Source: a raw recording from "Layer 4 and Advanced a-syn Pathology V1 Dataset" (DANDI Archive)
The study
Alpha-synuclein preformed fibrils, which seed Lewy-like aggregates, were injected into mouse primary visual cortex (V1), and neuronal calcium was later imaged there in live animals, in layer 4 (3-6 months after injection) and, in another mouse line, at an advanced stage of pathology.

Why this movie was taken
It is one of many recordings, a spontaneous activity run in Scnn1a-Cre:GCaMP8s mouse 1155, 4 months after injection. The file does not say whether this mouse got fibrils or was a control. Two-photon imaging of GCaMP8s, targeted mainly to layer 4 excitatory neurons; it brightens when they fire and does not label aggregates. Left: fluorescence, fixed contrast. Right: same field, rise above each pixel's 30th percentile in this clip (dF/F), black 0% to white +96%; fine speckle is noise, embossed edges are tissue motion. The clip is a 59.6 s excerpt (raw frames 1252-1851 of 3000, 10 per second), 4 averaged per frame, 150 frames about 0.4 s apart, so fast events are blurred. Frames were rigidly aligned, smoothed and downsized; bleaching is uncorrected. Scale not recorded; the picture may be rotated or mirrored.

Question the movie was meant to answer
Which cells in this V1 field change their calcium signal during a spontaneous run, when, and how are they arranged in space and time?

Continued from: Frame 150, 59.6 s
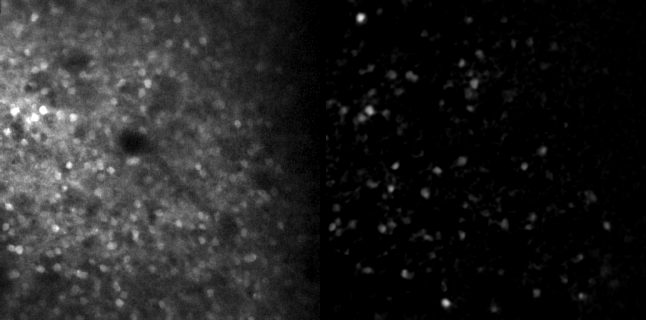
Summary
In V1, layer 4 excitatory neurons combine thalamic input with excitation from one another, while unlabelled inhibitory cells probably help end their firing. Spikes admit calcium and brighten GCaMP8s, which fades as calcium is cleared.

Over this minute the network stayed sparsely active and its active set kept changing, in bouts that typically lasted about 2 s, a few over 10 s. Most cells raised at 0 s had faded by 4 s. Different neurons then took over, such as a vessel-rim soma bright from 31 to about 35 s and a margin soma still bright at 43.6 s. The amount of activity also rose and fell. Of about 150 well-isolated somata, roughly six were strongly raised at any moment between 3 and 16 s. Turnover and number grew from 16 s to a maximum of about 20 near 28 s, dipped at 30 s, stayed high until about 38 s, and sank to two to four at 46-47 s. A second, smaller rise peaked at 56 s, and about four remained at 59.6 s. Local groups lit up at 20-23 s. Broad neuropil glows came and went throughout. Those at 6.8 and 18.4 s coincided with tissue motion, but those at 24.8-26 and 32 s did so little or not at all.

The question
The movie answers this largely for well-labelled somata. It shows which change and roughly when: the strongly raised sets at 0, 18.0, 25.2, 48.4 and 59.6 s share at most two cells, and they are scattered across the labelled field. Onsets are mostly staggered. Local grouping is clearest at 20.4-23.2 s, in a cluster of about six somata and an arc of four above the vessel. Over the whole minute, however, neighbouring somata are no more correlated with each other than expected by chance, so such groups are episodes rather than a rule. The same comparison in another mouse's spontaneous run finds strong co-activation at all distances, so it could have shown it here. Whether neuropil glows are field-wide events stays open. Their strength does not follow sideways motion and rises weakly with the number of active somata, which favours shared activity, and neuropil in mouse V1 is known to be highly correlated across a field [PMC5519560]; but shifts in focal depth are not excluded. Spike timing, cells on the poorly labelled side, and neurons active for most of the clip, whose baseline is raised, are poorly captured. Fibril effects cannot be judged.

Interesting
1. Some neurons re-enter activity after long gaps. Below the vessel two touching neurons share one bright spot: one is active at about 4-11 s and again from 46 s, the other at 15-20 s and again at about 50-56 s. Two other positions are raised at both 0 and 59.6 s. This could reflect preferred ensembles or simply excitable cells. Fairly sure of the recurrence, unsure of its cause. Test: extract demixed traces from all 3000 raw frames and compare co-activation with time-shifted data.

2. Local neuropil glow sometimes accompanies or slightly precedes nearby somatic firing, and somata outlast it (15.6-16, 22.0-23.2, 58.0-59.6 s). Arriving input might trigger firing that recurrent excitation prolongs. Low to moderate confidence, since focus and out-of-focus light contribute. Test: image thalamic axons and soma-targeted GCaMP together, with a static reference fluorophore.

3. Bouts of several seconds often taper in stages, more slowly than GCaMP8s clears calcium after a brief burst. Declining spike rate is likeliest, but impaired calcium clearance is possible. Moderately sure of the slow decay. Test: combine cell-attached recording with imaging, in fibril-injected and control mice, while tracking pupil and running.

